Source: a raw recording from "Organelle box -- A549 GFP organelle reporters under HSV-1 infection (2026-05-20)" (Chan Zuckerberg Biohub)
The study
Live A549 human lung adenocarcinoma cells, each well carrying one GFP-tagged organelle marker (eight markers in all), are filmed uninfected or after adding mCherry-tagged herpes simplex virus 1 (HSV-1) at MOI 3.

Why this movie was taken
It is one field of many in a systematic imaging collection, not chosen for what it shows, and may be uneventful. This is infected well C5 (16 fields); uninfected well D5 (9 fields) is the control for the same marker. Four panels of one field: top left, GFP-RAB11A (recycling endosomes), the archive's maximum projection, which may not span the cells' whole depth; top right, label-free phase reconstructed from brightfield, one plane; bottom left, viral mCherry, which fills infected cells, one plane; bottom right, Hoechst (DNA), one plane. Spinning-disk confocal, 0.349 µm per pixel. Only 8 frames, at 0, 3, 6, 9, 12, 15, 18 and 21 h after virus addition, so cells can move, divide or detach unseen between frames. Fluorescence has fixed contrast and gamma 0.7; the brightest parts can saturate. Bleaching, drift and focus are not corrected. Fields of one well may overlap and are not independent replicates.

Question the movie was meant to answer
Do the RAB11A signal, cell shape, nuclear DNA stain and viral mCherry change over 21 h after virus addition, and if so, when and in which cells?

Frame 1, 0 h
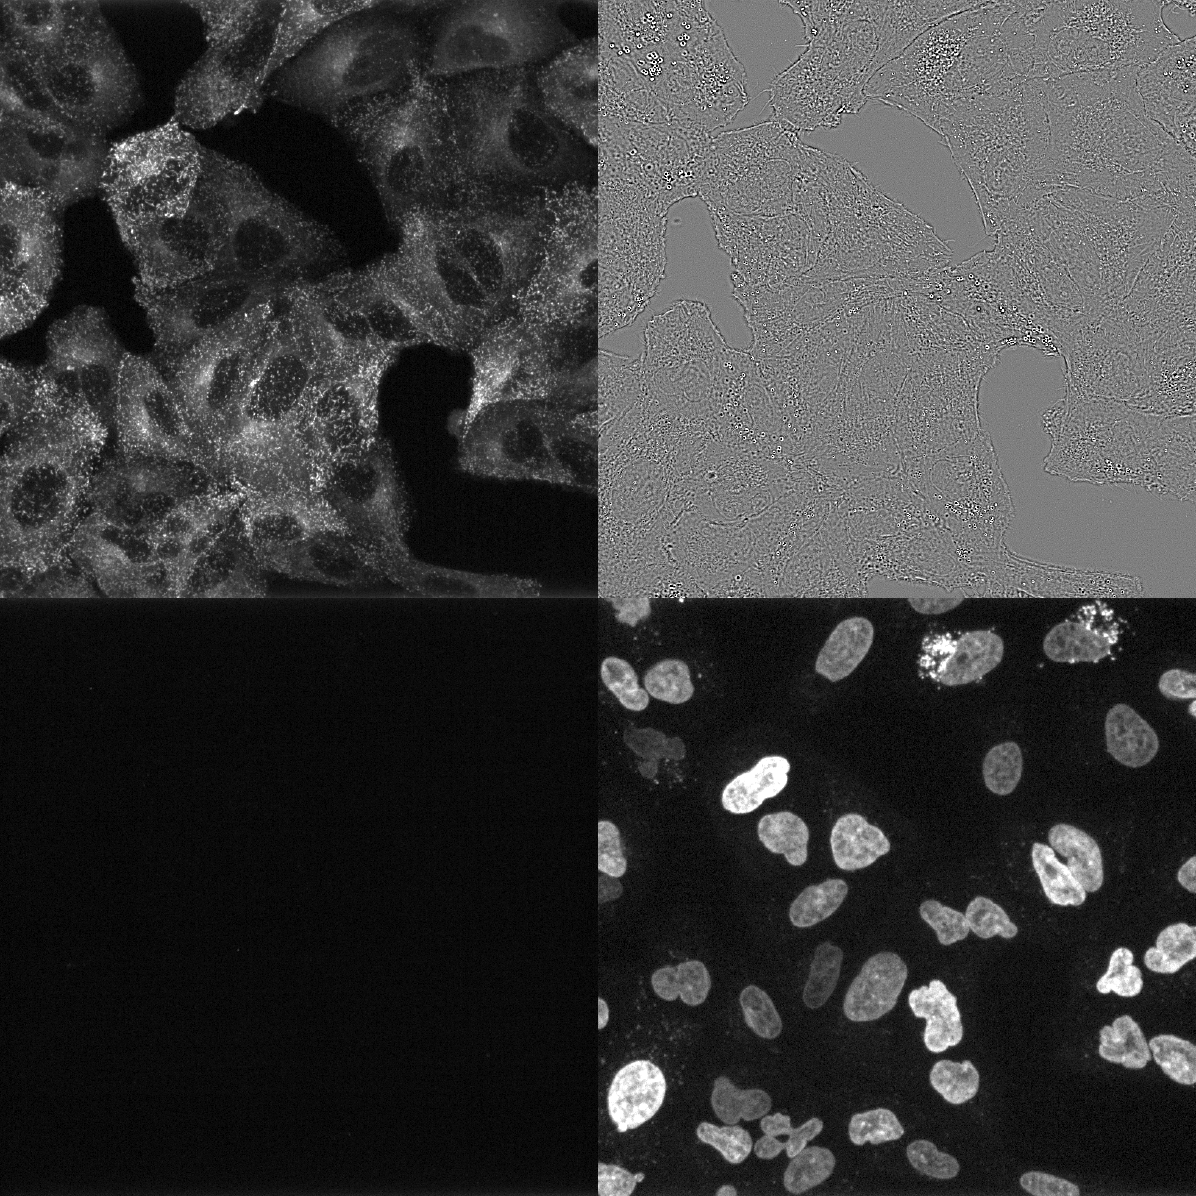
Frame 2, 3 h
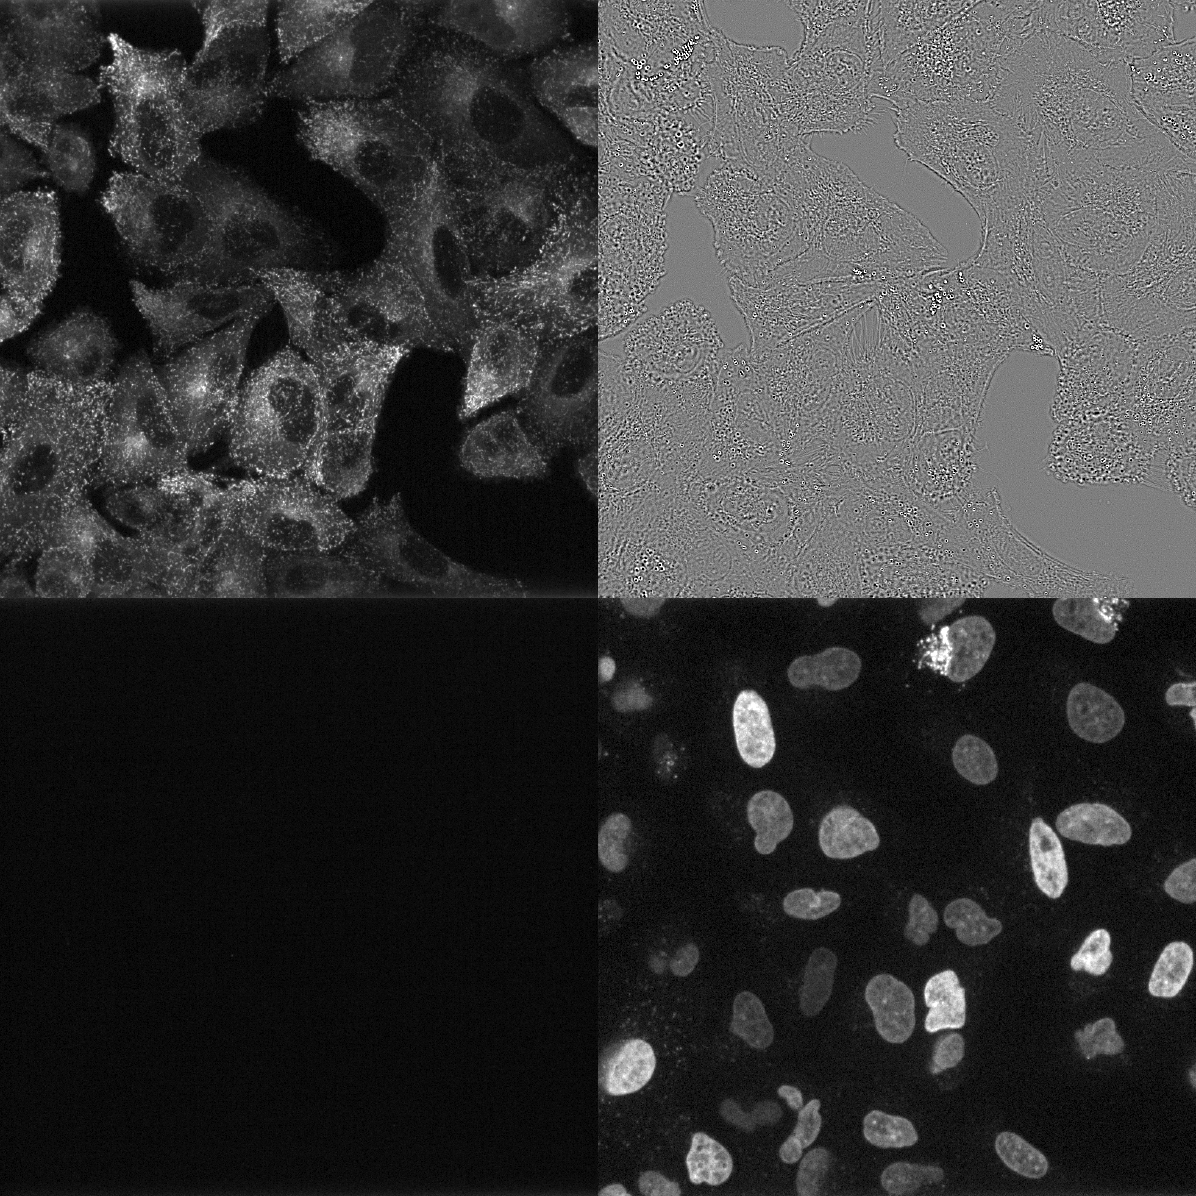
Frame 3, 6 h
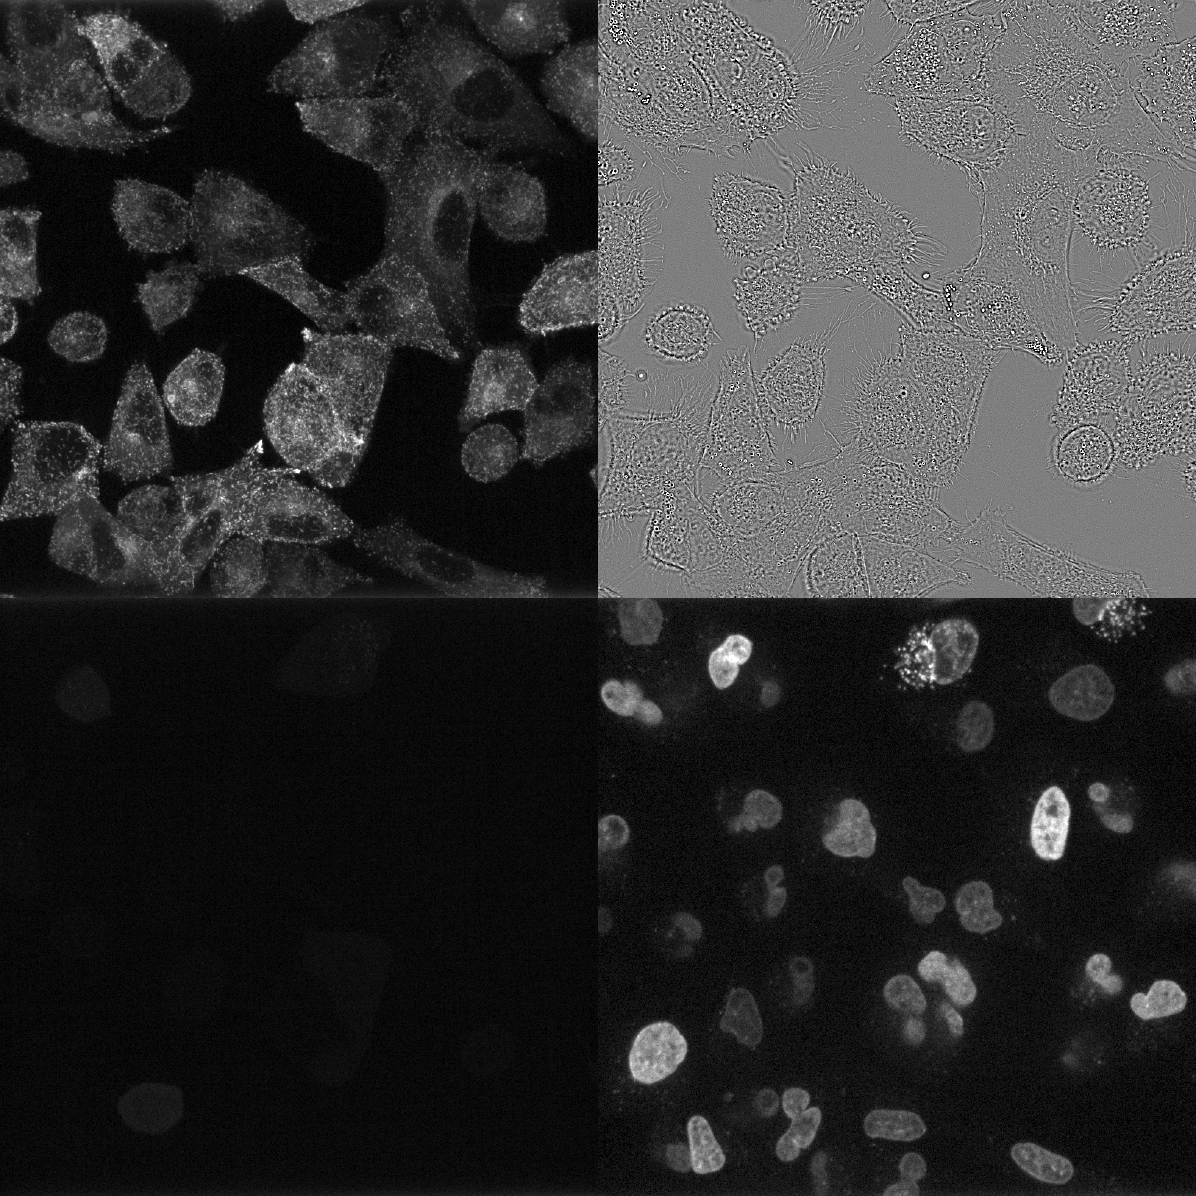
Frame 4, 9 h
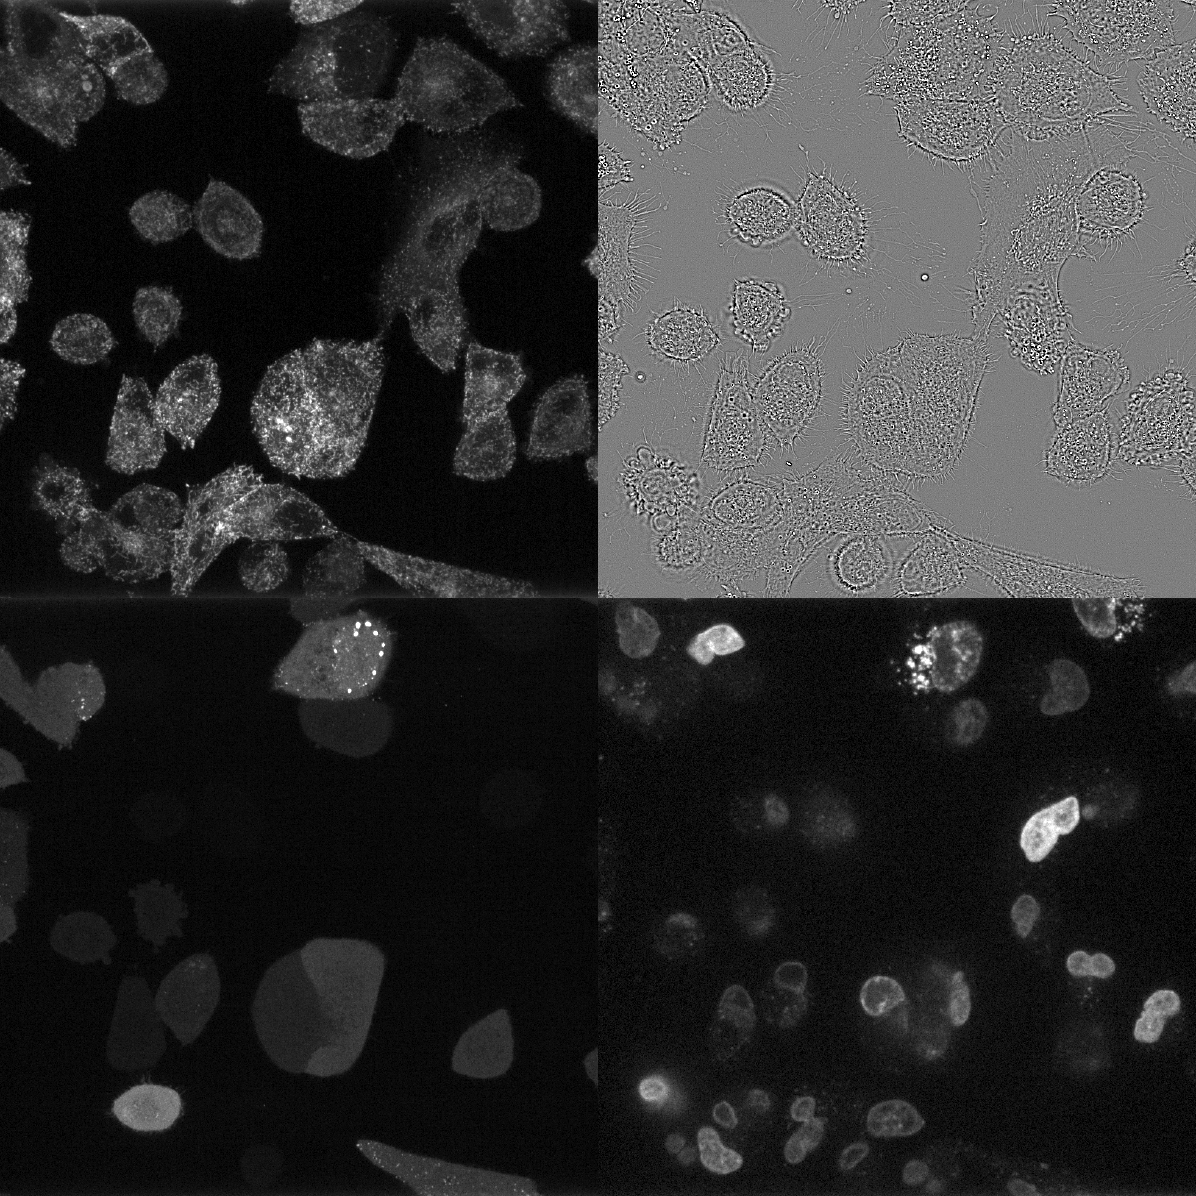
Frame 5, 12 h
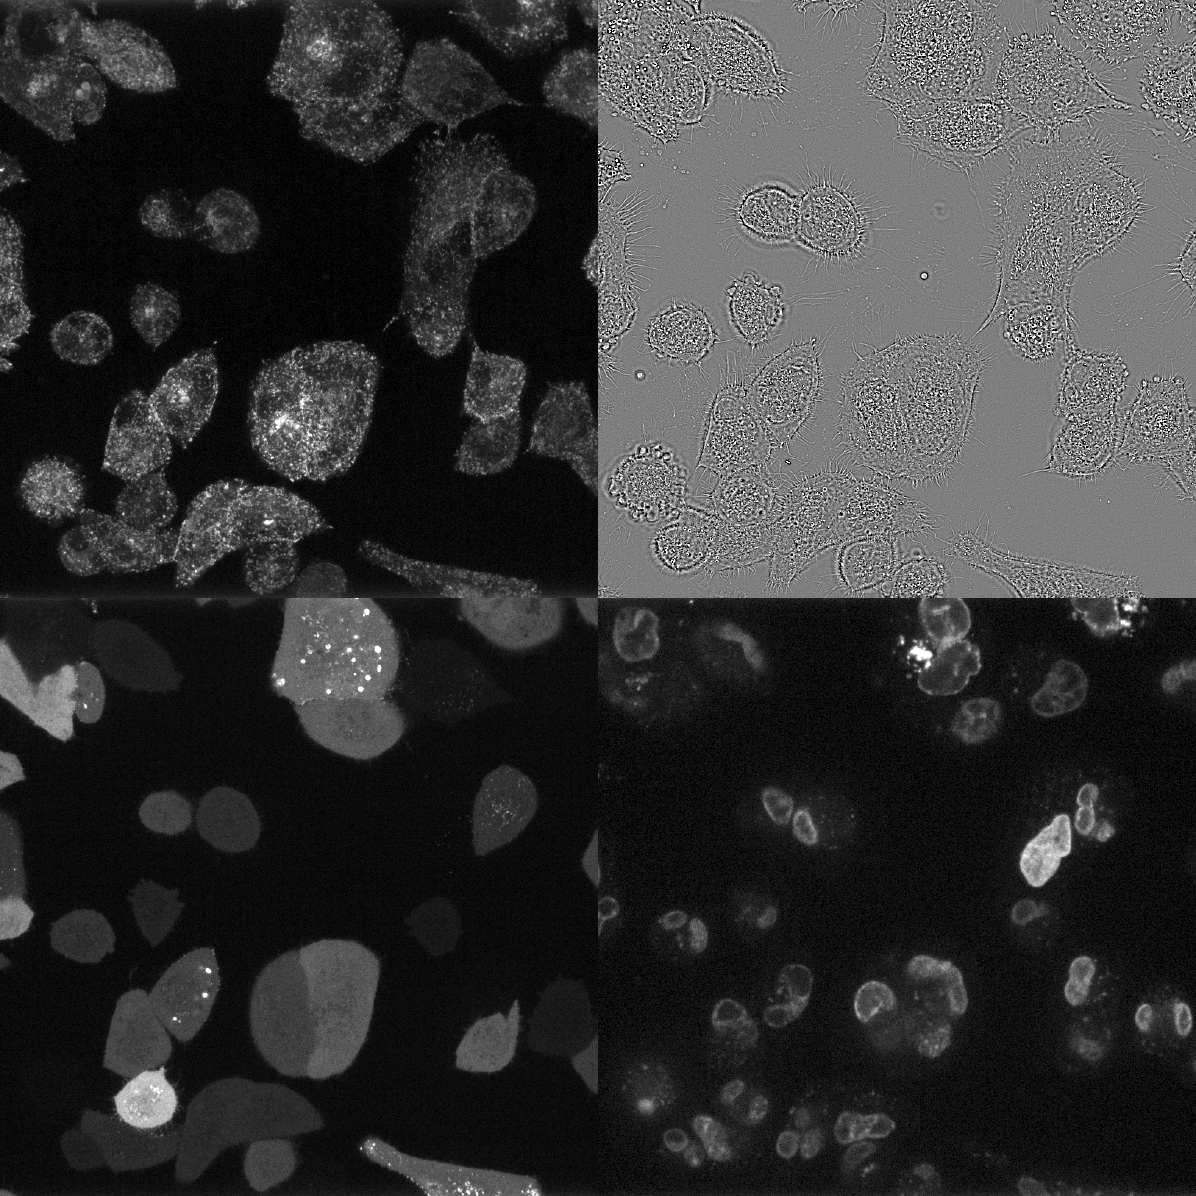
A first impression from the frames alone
The sheet contracts before viral mCherry is detectable, and the cell that stays spread is the last to express. Seen: cell cover falls from 81% to 61% between 3 and 6 h, when only a few cells have just-detectable mCherry, and reaches 46% at 9 h. Several compact cells are still barely positive at 9 h. The elongated cell stays spread with a filled nucleus to 12 h and becomes faintly positive only at 15 h. The earlier notes report that uninfected D5 fields spread over the same hours. Inference: contraction needs only entry, tegument proteins or early viral genes, and a cell that resists contraction may have received less virus or entered late. Maturation delay of mCherry could explain part of the order. A paracrine or inoculum effect would predict that the late cell should also contract, unless it was resistant for another reason.

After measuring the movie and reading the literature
Many infected cells shrink before viral colour is detectable
In one well of herpes-infected lung cells, 26 of 36 tracked cells whose viral colour appeared after 6 hours had already shrunk in an earlier frame, but we cannot tell whether shrinking truly comes before viral protein or only before the camera can see it.

The tests that would settle the cause (mock inoculum, UV-inactivated virus, a polymerase inhibitor, an immediate-early reporter) cannot be run on these movies. What follows is order, not mechanism.

Within nine hours of adding HSV-1 the A549 sheet breaks into compact cells. In the main field cover falls from 82% at 3 h to 60% at 6 h and 45% at 9 h. All three other infected fields opened do the same, while both named uninfected fields keep spreading. Main-field nuclei hardly decline, and phase shows rounded cells with fibres trailing over the ground they left. The cells contract. At 3 h no nucleus exceeds the control range of viral mCherry; at 6 h 11-26% per field do. The reader's observation stands.

Cell by cell, I tracked 50 interior cells in four fields. Those first positive at 9 h had shrunk by over 20% at 6 h in 18 of 22 cases; those first positive at 12-15 h in 3 of 14, similar to uninfected cells (3 of 19, 4 of 18). Permuting within fields gives p = 0.002, but the grouping was chosen after seeing the data. Among 36 cells with onset after 6 h, contraction came earlier in 26 with a 20% cut and 19 with a 30% cut, usually by one frame. The other 14 were positive at 6 h, so their order is unknown.

Several results go the other way. Onset does not rank significantly with area loss at 6 h (p = 0.10) or at all at 9 h (p = 0.88). Same-frame correlations of area and mCherry change sign between fields. Some cells turn on while spread.

The cell that 'resists' is spread at 9 h, narrower at 12 h and faintly positive at 15 h. It looks like a late follower, although whether it shrinks before or with onset depends on the cut.

Early viral stages cannot be called sufficient. The promoter is not given, mCherry must mature, and contracted cells already have slight excess signal at 6 h. Geometry may add to the lag: mCherry is a single plane, and a rounding cell fills it better, so dim signal could become visible only after contraction. GFP projection and gamma cannot explain the lost cover, which phase also shows. In fibroblasts, a mutant with late translational shutoff infects without rounding (PMC10317221).

HSV-1 rounding and variable onset are known. The nearest paper opened, PMC6249643, follows HSV-1 shape change without this per-cell order. What remains is a modest ordering within an ordinary cytopathic effect, from one well.

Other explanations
1. Reporter lag: viral genes are already active in contracting cells, and mCherry is seen later because of promoter timing (unknown), maturation and threshold. Compatible with the best explanation, and removes the claim that early stages suffice. Near-threshold signal in contracted cells; very faint patches by eye at 3 h in C5_10 and C5_15. About 65% that it explains most of the lag.
2. Imaging geometry: mCherry is one confocal plane, GFP a projection. A cell that rounds up fills the plane better, so dim mCherry may become detectable only after contraction, producing the order. For: not tested, since the mCherry stack is absent. Against: some spread cells are clearly positive, and mCherry was read over nuclei, where cells are thick. About 15% as a main cause of the order; it cannot cause the loss of cover, which phase shows too.
3. Inoculum, medium or paracrine effect. For: no mock inoculum, one well each; cover stalls by 3 h while controls expand. Against: cells in the same medium contract at different times in relation to later onset. About 10% as main cause.
4. GFP dimming, focus or segmentation. Against: retraction in phase; late GFP and mCherry footprints agree in three fields (IoU 0.82-0.92) but only 0.66 in C5_11, possibly because dim cells fall below the cut. About 2% for the field-wide fall; real noise in single-cell areas.
5. Detachment. Nuclei at 3/6/9 h: main 42/38/37, C5_11 39/43/40, C5_15 38/36/31, C5_10 45/46/37. Some loss or overlap is possible in the last two; about 5% as main cause.
6. Late cells got less virus (reader's inference): untested; intrinsic variability would look the same.

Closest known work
Nearest: PMC6249643 (opened): label-free live imaging of HSV-1-GFP (CMV promoter, MOI 10) in HeLa; CPE from 8-10 h. Same: shape change followed in reporter-virus infection. Differs: HSV sampled at 0, then 8-16 h, no per-cell order of contraction and reporter onset in the passages read. Left as new: only that per-cell order, in A549, at 3 h resolution.
PMC5671993 (opened): time-lapse of an mCherry HSV-1, MOI 5; onset differs between cells by more than 3 h. No shape measure in passages read.
PMC5676043 (opened): single-cell tracking of HSV-1 reporter, with cell size and roundness among features tested as predictors of expression. Passages read do not treat contraction preceding the reporter.
PMC5215335 (opened): HSV-1 lacking pUL7/pUL51 rounds cells faster, with weaker focal adhesions; fixed cells, mutants.
PMC10317221 (opened): a VP22-deleted virus with late translational shutoff replicates without rounding human fibroblasts, suggesting late proteins cause CPE there; counts against 'early genes suffice', in another cell type.
PMC11496782 (opened): Japanese encephalitis virus, not HSV.
PMC11180103 (search result only): automated label-free CPE detection including HSV.

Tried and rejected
Same-frame correlation of cell area with mCherry: inconsistent (C5_11 6 h rho -0.56, p = 0.001; C5_15 9 h rho +0.58, p = 0.009; C5_10 12 h +0.51, p = 0.005; most others not significant; one pre-expression value, C5_11 0 h -0.39, p = 0.04, shows the noise).
Rank correlation of onset with 6 h area loss: rho 0.24, p = 0.10 pooled, and not significant in any single field; with 9 h loss rho -0.02, p = 0.88. With absolute 6 h area rho 0.34, p = 0.017, but this may reflect initial size.
Area of mCherry-negative cells 3 v 6 h: p 0.007 and 0.013 in two fields, 0.14 and 0.077 in two.
Cells positive at 6 h: median area ratio 0.81, 43% shrunk >20% from 3 to 6 h (n = 14); order untested. Only 7 of 12 cells with 12 h onset and 0 of 2 with 15 h onset had shrunk >20% by 9 h.
Not run: sub-threshold integrated mCherry per cell over the stack (one plane only), matched chance rate for 'shrank earlier', blinded track correction, field overlap check.

